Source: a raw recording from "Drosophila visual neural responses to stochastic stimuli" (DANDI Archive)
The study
The authors use two-photon microscopy to image neurons of the motion-detection circuit in the optic lobe of living Drosophila viewing visual stimuli. They alter ion channel expression in single cell types to ask how input timing sets the speed tuning of direction-selective T4 and T5 cells.

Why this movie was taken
It is one of many recordings of Tm3 neurons, excitatory medulla inputs to T4, made in control and manipulated flies to measure response dynamics. This female is a control with no manipulation listed (label Tm3_ArcLD). The single grey panel shows fluorescence of the voltage indicator ArcLight (930 nm excitation), which dims slightly on depolarisation. Visual stimuli were used in the session, but what was shown during this clip is not stored. The clip is an excerpt (raw frames 4411-5190 of 10060) running 0-59.69 s: 195 frames, about 0.31 s apart, each averaging 4 raw frames, assuming 13 Hz (the series header says 3 Hz, taken as an error). Averaging hides fast signals, and voltage changes may be too small to see. Frames appear already motion-corrected, so black margins or jumps may be artefacts; horizontal stripes or uniform flicker are probably stray stimulus light. Bleaching is uncorrected; contrast is fixed, with 1 px smoothing. Scale is not recorded; orientation may be rotated or mirrored.

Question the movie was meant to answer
Does ArcLight fluorescence in Tm3 neurons change over time during a visual-stimulus session in a control fly, and if so, where and how fast?

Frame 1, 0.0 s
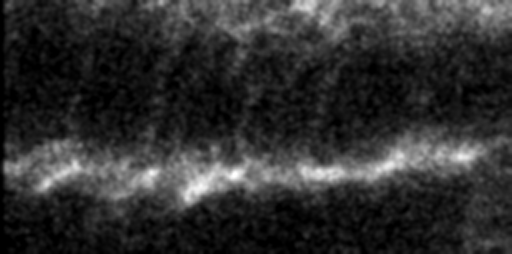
Tm3 neurons carry brightness increments (ON signals) through the medulla to the T4 motion detectors. Each cell runs roughly along a column, gathering input in the outer medulla layers, arborising again in M9-M10, and continuing to the lobula. In other work, light hyperpolarises L1, which then releases less inhibitory glutamate. Tm3 depolarises and passes fast, transient cholinergic excitation to T4 dendrites in M10, where its timing relative to slower or inhibitory inputs helps set direction and speed tuning. ArcLight sits in the Tm3 membrane and should dim slightly during depolarisation, so this control recording probes the cell type's normal voltage dynamics.

Here the Tm3 population forms two labelled layers: a dense, continuous band, probably the M9-M10 arbors, and a more diffuse one at the opposite edge, probably outer-medulla arbors around M5. Faint, roughly parallel neurites cross the dark gap between them, as expected of columnar axons, too thin to hold much labelled membrane. Neighbouring arbors merge along the dense band, and its bright clumps probably mark densely packed or strongly expressing membrane rather than more hyperpolarised cells. One frame gives only baseline brightness, so whether Tm3 is at rest or already responding cannot be told yet.

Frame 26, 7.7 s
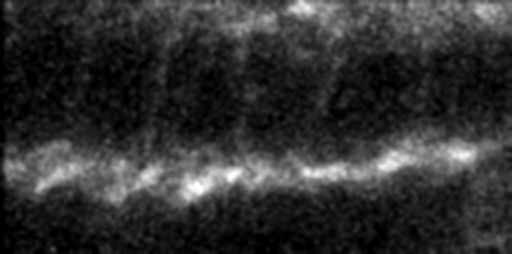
The Tm3 population shows no resolvable voltage response over these 7.7 s. The M9-M10 arbors keep about the same brightness along the whole layer, with no sustained dimming that would report lasting depolarisation. Individual clumps brighten and fade from frame to frame, but without a trend or a spread to neighbouring arbors, so this is probably photon noise and slight tissue movement. The same clumps persist in place, which supports reading them as dense or strongly expressing membrane rather than hyperpolarised cells.

This does not mean Tm3 is silent. In other work its ON responses are brief and graded, and each cell sees only a small patch of the visual field. Small ArcLight dips at different times in neighbouring columns would largely cancel in the merged layer, and frame averaging blunts them further. The columnar axons come in and out of visibility between the two layers, probably because so little labelled membrane gives few photons per frame, with slight movement adding to it, and not because they change voltage.

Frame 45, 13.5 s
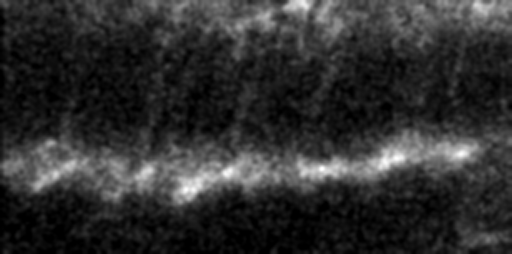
The Tm3 population dims once, briefly, across nearly the whole M9-M10 layer. At 8.3 s these arbors lose about 10% of their brightness within one 0.3 s frame, against a usual frame-to-frame scatter of about 3%, and they are back to baseline by 8.9 s. Every stretch of the layer falls by about 9-13% except the one at the far end of the rising part, which does not change. The outer-medulla arbors fall only about 3% and recover more slowly. ArcLight dims on depolarisation, so a short ON response shared by many columns would look like this. The arbors also keep their places and outlines, so movement does not obviously explain it. One dip without a known stimulus cannot be told from a fluctuation in excitation or detection.

Apart from that dip, both arbor layers keep their brightness through 13.5 s, and the brightest clump only wavers within the flicker. No shift in mean potential lasting seconds is seen, as expected of a neuron that, in other work, signals increments transiently. Segments of the columnar axons appear at different moments, as expected of thin neurites near the noise. ArcLight bleaching is not obvious.

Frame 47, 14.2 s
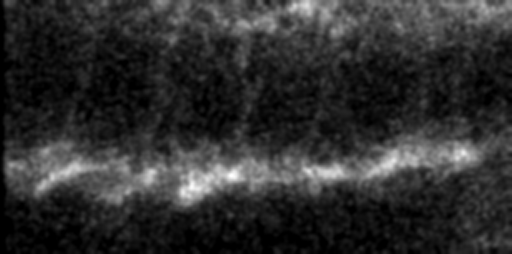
The Tm3 tissue moves, and no voltage response can be separated from the movement. Between 13.8 and 14.2 s the fine outlines of the M9-M10 arbors change more than between any earlier pair of frames: a short streak near one end of the layer lengthens into a smooth curved strand, while the compact clump on the rising part of the layer dims and spreads out. The labelled tissue slides along the layer at the same time, and a dark margin opens at one edge. Depolarisation would dim ArcLight but leave the membrane's outline in place, so the microscope is probably sampling a slightly different depth of the same terminals.

The M9-M10 layer is also about 5% dimmer than usual at 14.2 s, little more than its scatter, and the outer-medulla arbors do not dim with it, which argues against a depolarisation of whole cells. One columnar neurite becomes clearer along most of the gap, and a faint labelled patch beyond the M9-M10 layer is nearly lost. The cause is probably a small brain movement, perhaps from muscle contraction or the fly struggling, though none of that is visible. Any small voltage response here would be hidden.

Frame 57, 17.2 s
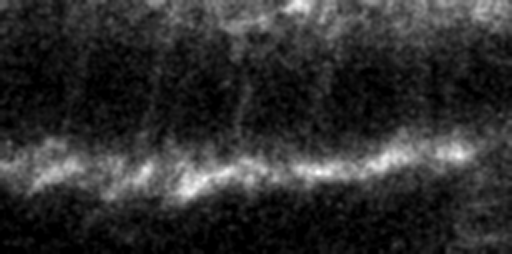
The Tm3 tissue first moves further and then returns, so the disturbance at 14.2 s was the start of a brief, reversible displacement. The shift is greatest at 14.5-14.8 s, when both arbor layers have moved along the layer and also across it, and it has nearly ended by 15.1 s. The long curved strand in M9-M10 has shortened to a streak by then, the clump on the rising part of the layer is compact again and the faint patch beyond M9-M10 is back. A voltage signal would not move membrane outlines and then restore them, so this supports a short brain movement, though its trigger is unseen.

From about 15 to 17.2 s the Tm3 population shows no resolvable voltage change: both arbor layers hold their brightness, and the small local changes in M9-M10 stay within frame-to-frame flicker. Several columnar axons appear at fairly regular spacing, as expected of a cell type repeated across neighbouring columns, and their patchy visibility fits thin neurites that give few photons rather than electrical activity.

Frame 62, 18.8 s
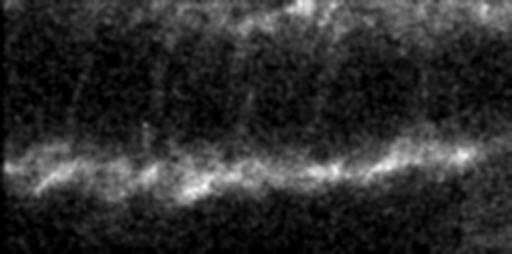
The Tm3 population dims slightly again at the end of the interval, about 10 s after the dip at 8.3 s. At 18.8 s all stretches of the M9-M10 layer are weaker, by 3-7%, and the brightest clump looks more diffuse. The outer-medulla arbors are about 3% lower at 18.5 s and 2% lower at 18.8 s, which is within their scatter. A decrease shared along the layer is the direction ArcLight takes on depolarisation, but at about 5% it is less than twice the usual flicker, so alone it is not a resolved response.

The tissue shifts only slightly in this frame, less than in many frames without dimming, so movement is a weak explanation. A short axon segment does sharpen just above the layer and the neighbouring axon fades, as thin neurites do from frame to frame. Before 18.5 s the M9-M10 arbors keep their layout, and the small clump beside the brightest one only tightens and loosens within the noise.

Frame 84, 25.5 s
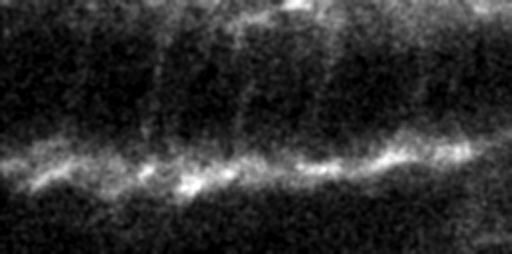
The Tm3 population recovers from the mild dimming at 18.8 s. The whole M9-M10 layer is back at its usual brightness by about 20 s, and the brightest clump is strong again. The tissue then slides back and forth along the layer, with excursions at 19.4, 20.9 and 21.8 s; a dark margin appears with each and is gone from 22.5 s. Brightness does not follow these excursions, so sideways movement is a poor explanation for shared dimming.

Between 21.5 and 21.8 s fine outlines change sharply as the tissue slides: an outer-medulla branch becomes a smooth strand, and near 22.2 s a sharp bright spot appears beside the brightest M9-M10 clump. By 25.5 s the spot has softened. Such detail probably reflects movement, depth and noise. At 23.7 s the M9-M10 layer falls by about 7% for one frame, but the outer-medulla arbors do not, so a depolarisation of whole cells is not supported there. One columnar axon can be followed across most of the gap by 25.5 s. The layers are not dimmer overall, so bleaching remains slight.

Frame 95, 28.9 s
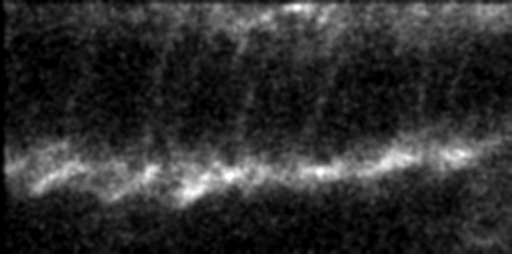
The Tm3 population dims again, and this time both arbor layers take part. At 28.0 s every stretch of the M9-M10 layer is 6-10% weaker, and it is still about 6% down at 28.3 s, when the outer-medulla arbors are also about 6% down. Both are near baseline by 28.6-28.9 s. This comes about 20 s after the dip at 8.3 s and 9-10 s after the weaker one at 18.8 s. A spaced, brief loss of ArcLight signal in input and output arbors together is what repeated ON depolarisation across columns would give, although the stimulus times are unknown and a fluctuation of the recording is not excluded.

The arbors keep their places through the dip, and the tissue is displaced no more than at other moments. The small clump beside the brightest one is a short streak at 27.7 s and an oblique strand by 28.9 s, and neighbouring arbors slant the same way, probably because similarly shaped Tm3 terminals repeat from column to column. Several axons are clear across the gap at 26.2 s and weaker by 26.8 s while the arbors below barely change, as expected of neurites with little membrane.

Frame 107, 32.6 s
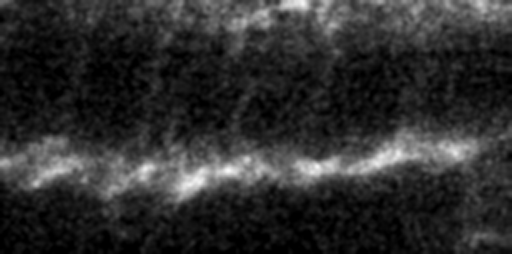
The Tm3 population shows no resolvable voltage response through 32.6 s. The M9-M10 arbors stay about equally bright along the layer, and the brightest clump only varies in texture. The small neighbouring arbor breaks up at 30.2 s, tightens into a streak by 30.8 s and is patchy again at 32.6 s. That back-and-forth is no larger than flicker, so it gives no sign of a lasting depolarisation.

The tissue does move at the end. Between 32.3 and 32.6 s both arbor layers and the faint patch beyond them jump together, along the layer and also across it, the largest displacement so far. The dark margin disappears in the same frame, yet the arbors keep their oblique slant, so it is probably real terminal shape. The cause of the jump is not visible.

At 31.4 s one columnar axon can be followed down to the M9-M10 layer just beside the brightest clump, as expected of a neurite feeding a terminal there, although merged arbors prevent assigning it to one cell. At 32.0 s only its lower segment is sharp, and by 32.6 s it is faint while the arbors below hold their brightness, which fits a thin neurite near the noise.

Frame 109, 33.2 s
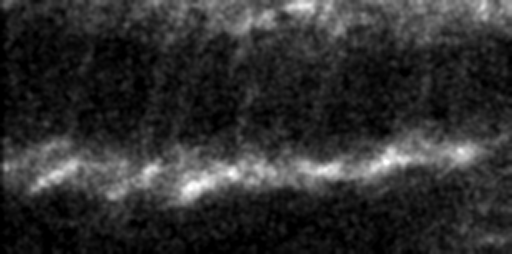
The Tm3 population dims briefly while the tissue recovers from its jump. At 32.9 s both the M9-M10 arbors and the outer-medulla arbors are about 7-8% weaker, with every stretch of M9-M10 down by 3-9%; by 33.2 s M9-M10 is about 4% down and the outer arbors are nearly back. Dimming of both arbor layers together is the direction of a depolarisation shared across columns. It comes about 5 s after the dip at 28.0-28.3 s, but also one frame after a large displacement, so movement during the averaged frames could produce it.

By 33.2 s the layers and the faint patch beyond M9-M10 have moved back to their usual position, so the shift seen here is the return from 32.6 s. Neighbouring arbors keep their oblique shapes and spacing throughout, which supports reading the slant as real terminal shape. One columnar axon sharpens just above these arbors at 32.9 s, then becomes patchy along the gap.

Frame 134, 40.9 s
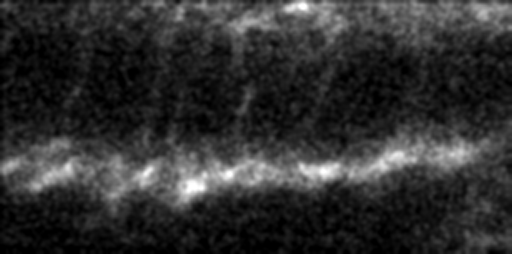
The Tm3 population dims together once more, at 38.5 s, about 10 s after the dip at 28 s. The M9-M10 arbors are about 8% weaker, with every stretch down by 5-10%, and the outer-medulla arbors are about 6% weaker at 38.2-38.5 s. M9-M10 is back by 38.8 s. The tissue stays in place no worse than in neighbouring frames, so movement is not an obvious cause. Dips near 8.3, 18.8, 28 and 38.5 s now suggest a repeated, brief depolarisation across columns, as a full-field ON step might evoke. In cultured cells ArcLight changes by roughly 35% for a 100 mV step (PMC3842285), so 8% is a plausible size for a graded response. The stimulus is unknown, so this stays a candidate.

The small M9-M10 arbor beside the brightest clump fades in the same frame, and so does the clump, so this arbor is not acting alone. Its other changes, diffuse at 35.7 s and a sharp oblique streak by 39.7 s, are close to flicker.

At 39.7 s several columnar axons can be followed at once, at fairly regular spacing, some nearly down to the M9-M10 layer; by 40.9 s the middle one is mainly a short mid-gap segment. Neither layer shows progressive loss of brightness, so bleaching remains slight.

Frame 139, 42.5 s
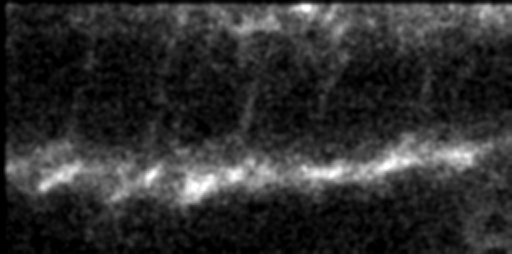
The Tm3 population shows no resolvable voltage response, and the tissue shifts slightly again at the end. Both arbor layers keep their brightness through 42.2 s. The small M9-M10 arbor beside the brightest clump softens at 41.2-41.5 s, then becomes an oblique streak by 41.8 s, again wavering within flicker. By 42.5 s both layers have moved together and dark margins have opened at two edges, yet the slanted arbors keep their shapes. This is mostly a sideways displacement.

At 41.5-41.8 s one columnar axon can be followed across most of the gap to just above that small arbor, so it probably feeds a terminal there. By 42.2 s the axon has largely faded while the arbor stays bright. If they belong to the same cell, that disagreement argues against a voltage change and for a thin neurite whose few photons vary from frame to frame, perhaps with slight movement.

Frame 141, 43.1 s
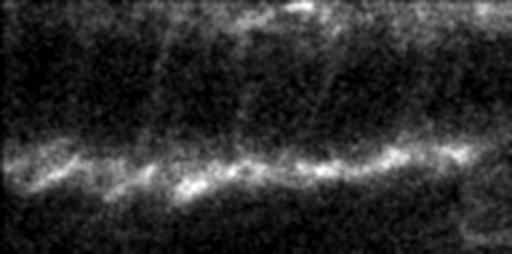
The Tm3 tissue moves back from the displacement at 42.5 s, and the imaging plane probably settles at a slightly different depth, with no resolvable voltage response. The dark margins are largely gone by 42.8 s, and both arbor layers have moved together. By 43.1 s the slanted M9-M10 arbors beside the brightest clump are longer, more continuous oblique strands, and a thin curved process is clearer in the faint patch beyond the layer. That process may be labelled neurite on its way to the lobula, but its identity is uncertain. Membrane gaining outline in several places at once fits a depth change better than depolarisation, which should only dim it.

The axons trade visibility again: the one above the small slanted arbor appears through the upper gap from 42.8 s, while the middle one, sharp until then, becomes patchy by 43.1 s. The terminals below keep their brightness along the layer, so a large depolarisation shared across columns remains unsupported.

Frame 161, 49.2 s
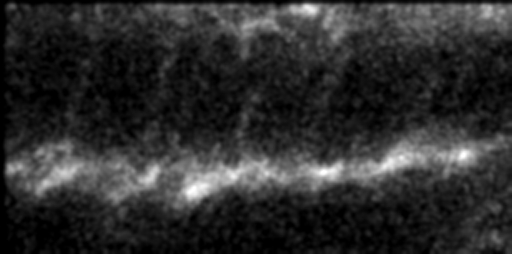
The Tm3 population dims briefly in both arbor layers at 48.3 s, about 10 s after the dip at 38.5 s. The M9-M10 arbors lose about 9%, with every stretch down by 5-14%, and the outer-medulla arbors lose about 7%. The outer arbors stay low at 48.6 s, and M9-M10 dips again, by about 5%, at 48.9 s; both have largely recovered by 49.2 s. This repeats the earlier spacing and again has the direction of a depolarisation shared across columns. The tissue is shifted sideways at 48.3 s, but similar shifts near 36.3 and 40.3 s brought no such dimming, so movement alone is a weak explanation. A stimulus still cannot be matched to it.

At 46.2 s the axons blur and M9-M10 looks softer, but its brightness falls by only about 4% and the outer-medulla arbors do not dim. The tissue has just shifted, so blur from movement is more likely than a response there. At 47.1 s about five axons cross the gap at fairly regular spacing, as expected of columnar cells. At 49.2 s outer-medulla branches converge on a short stub. It points towards the middle axon but ends above it, so whether they are one neurite is unclear.

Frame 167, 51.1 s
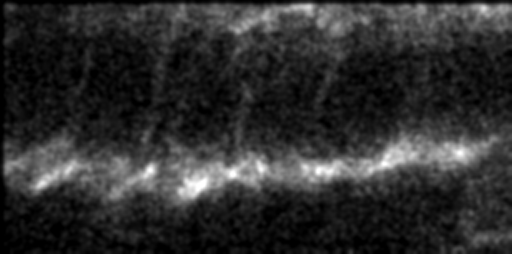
The Tm3 population shows no resolvable voltage response. The slanted M9-M10 arbors, broad at 49.2 s and softest near 50.2 s, narrow into crisp oblique strands by 51.1 s, and part of the thin process beyond the layer is visible again. Outline returning in several places could mean a slightly different depth, though noise contributes. The softening at 50.2 s is within flicker, and the layer keeps its brightness from end to end, so a large shared depolarisation is not seen in these seconds.

At 50.8 s both the stub below the outer-medulla branches and the middle axon are clear, and the axon runs down to the M9-M10 layer. They slant alike, but the top of the axon lies to one side of the stub's end, by roughly a seventh of the spacing between axons, with a dark gap between. They may be one Tm3 axon that leaves the imaging plane for a short distance, or two separate neurites. By 51.1 s the stub has faded, while a neighbouring axon can be followed across most of the gap.

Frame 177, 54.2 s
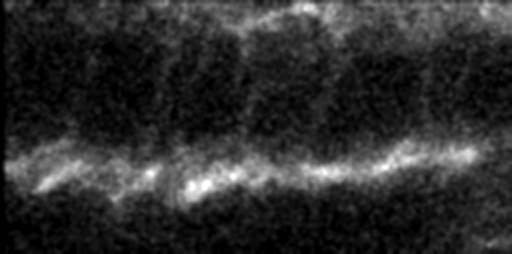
The Tm3 population shows no resolvable response shared by both arbor layers. The brightest clump is strongest near 51.7-52.0 s, a little weaker from 52.6 to 53.5 s, and bright again, but longer and broken into spots, by 54.2 s. Its weakening is part of a mild dip of the M9-M10 layer, about 4-5% at 53.2-53.5 s and strongest along the half that contains the clump. The outer-medulla arbors do not clearly dim with it, and the size is less than twice the usual flicker, so a local depolarisation of the terminals is possible but not resolved. The small arbor beside the clump fades and then regains a bright tip, again close to noise. The tissue is displaced along the layer at 54.2 s, which may also explain the dark gap between the two arbors.

The lower part of the middle axon stays visible until 53.5 s, while the terminals below vary independently. By 54.2 s it is fainter. The stub below the outer-medulla branches points towards it, but the axon's clear part begins to one side of the stub, so a single Tm3 axon linking the two arbors there remains uncertain.

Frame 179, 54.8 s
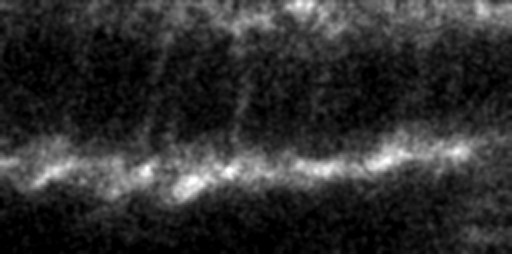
The Tm3 tissue slides back from its 54.2 s displacement and beyond its usual position by 54.8 s, with no resolvable voltage response. Both arbor layers shift together along the layer and the dark margin is gone by 54.5 s. The M9-M10 arbors stay about as bright from end to end, so no large shared depolarisation is seen here.

Fine membrane detail changes too. The dark gap between the brightest clump and its small neighbour partly fills in, a smooth outer-medulla branch breaks into patches by 54.8 s, and the thin process beyond M9-M10 becomes diffuse. Depolarisation should dim membrane without rearranging its outline, so movement, perhaps with a slightly different depth, plus photon noise is more likely.

The middle axon sharpens in its lower half from 54.5 s and reaches the M9-M10 layer, as a neurite feeding a terminal there would. A neighbouring axon also clears by 54.8 s while one farther along the layer fades. Axons change independently in this way from frame to frame, as expected of thin neurites near the noise.

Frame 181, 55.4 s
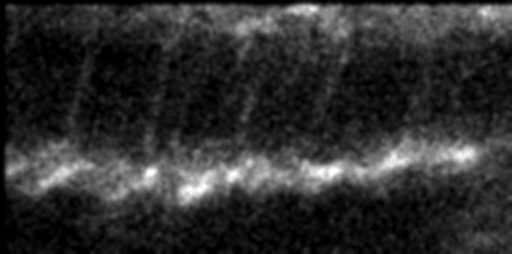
The Tm3 tissue shifts again and several columnar axons become clear together, with no resolvable voltage response. Dark margins have opened at two edges by 55.4 s and both arbor layers have moved together. Four axons now cross much of the gap, with fainter traces farther along; at 55.1 s most were weak or broken. Their similar slant and fairly regular spacing fit one Tm3 cell type repeated across neighbouring columns. Both arbor layers are also slightly brighter, by about 3-4% above their usual level, which is the direction of hyperpolarisation but close to flicker. The axons gain far more contrast, about 40%, so a slight change in depth combined with photon noise is more likely than voltage.

The axon above the small arbor nearly vanishes at 55.1 s while that arbor stays bright, then returns and reaches almost to its bright tip. This fits the reading that it feeds a terminal there. The brightest clump breaks into spots by 55.4 s but keeps its overall brightness, so it gives no sign of local depolarisation.

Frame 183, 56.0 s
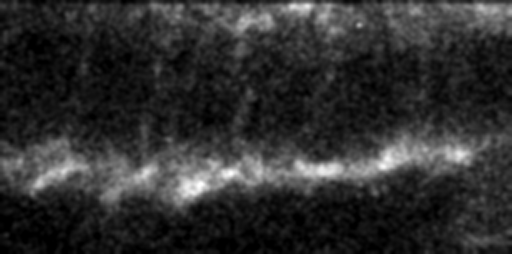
The Tm3 tissue slides back and the columnar axons fade together, while the M9-M10 layer brightens for one frame and then returns. Four axons crossed much of the gap at 55.4 s. They are weaker at 55.7 s and reduced to short segments by 56.0 s, as the dark margins close. ArcLight's usual few-percent change would not nearly erase an axon while most M9-M10 arbors below stay bright, so depth and noise are better explanations than depolarisation.

At 55.7 s the M9-M10 layer is about 8% brighter than usual, most of all along the rising part, and by 56.0 s it is about 3% below. The outer-medulla arbors change little across the same frames. A brief hyperpolarisation restricted to the terminals would look like this, but so would movement of a thick layer through focus, and a single frame does not decide between them.

The small arbor beside the brightest clump loses its compact tip and becomes a longer oblique strand by 56.0 s, and the thin process beyond M9-M10 is visible again from 55.7 s.

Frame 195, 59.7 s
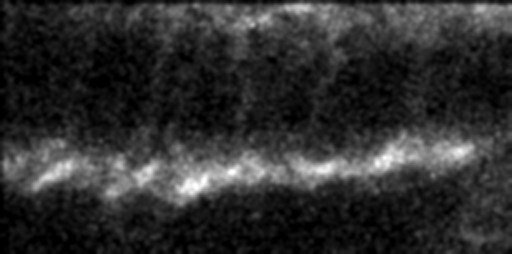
The Tm3 population dims once more across both arbor layers near the end of the clip. At 58.5 s the M9-M10 arbors are about 8% weaker, with every stretch down by 5-11%, and the outer-medulla arbors are about 4% weaker. By 58.8 s both are back at or above baseline. This is about 10 s after the dip at 48.3 s. The tissue is close to its usual position in that frame, so movement is not an obvious cause. A short depolarisation shared across columns fits, but the stimulus is unknown.

A separate displacement peaks at 57.2 s, when both layers move along and across the layer, and is over by 57.8 s; M9-M10 dims little during it. The small arbor beside the brightest clump tightens into a compact streak by 57.8 s and is broader and patchy by 59.7 s, without a lasting trend.

The middle axon reaches the M9-M10 layer at 56.6 s. At 57.8 s it runs almost without a break from the outer-medulla stub to that layer, but in other frames the two lie side by side, so one Tm3 axon linking them is possible rather than shown. Across the minute ArcLight shows no clear bleaching and no sustained depolarisation.

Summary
Tm3 neurons collect ON signals in the outer medulla and carry them along columnar axons to M9-M10. In other work, they excite T4 there with brief cholinergic signals. This control movie shows two labelled layers, probably the outer-medulla and M9-M10 arbors, with faint, regularly spaced axons between them.

Over 59.7 s both layers kept their average brightness, with bleaching under 1% and no depolarisation lasting seconds. Brief shared dips did occur, near 8.3, 18.8, 28.0, 38.5, 48.3 and 58.5 s. M9-M10 lost about 5-10% for one or two 0.3 s frames, and the outer-medulla arbors usually lost less, about 2-8%, with the weakest dip at 18.8 s. The tissue also moved repeatedly, most clearly at 14.5, 32.6 and 57.2 s, without explaining these dips. Axons and single arbors varied mainly from frame to frame, as expected of little membrane and few photons.

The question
Partly yes. Fluorescence changes in both arbor layers and along nearly all of M9-M10, within about 0.3 s, roughly every 10 s. Such regular timing is rarely matched when frames are shuffled (fewer than 1 in 1000), and outside the dips the two layers fluctuate independently. The direction is that of depolarisation. Flashes of 5 s are used in related work on Tm3 (PMC6845231); if light and dark alternated equally, an ON step would come every 10 s. This remains a candidate response, because the stimulus is not stored and the 10 s depends on the assumed 13 Hz rate. The dim background may fall too. Another control shows the same timing weakly, and other controls also tend to dim at these clip times although their excerpts start elsewhere, so a recording artefact is not excluded. Small column-specific responses remain untested. Raw frames aligned to the stimulus record would settle it.

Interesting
1. The dips recur about every 10 s in both input and output arbors. If they follow ON steps, the whole Tm3 membrane depolarises briefly and together across columns. I am fairly sure of the dips, but only moderately that they are voltage. Stimulus times, and a voltage-insensitive membrane marker in the same cells, would test it.

2. Several M9-M10 arbors slant the same way, and the slant survives shifts of the tissue (32.6, 42.5 s). Tm3 terminals may share an oriented shape, which could affect which T4 dendrites they contact. I am fairly sure of the slant, but not of its function; an oblique imaging plane could contribute. Sparse labelling with z-stacks, compared with connectome reconstructions, would test it.

3. The middle axon and an outer-medulla stub nearly join at 57.8 s, but averaged over the clip they lie side by side with a gap, whereas neighbouring axons run almost unbroken between the layers. They could be one Tm3 axon leaving the imaging plane or two neurites. Single-cell labelling would decide, and then signals in one cell's input and output arbors could be compared.

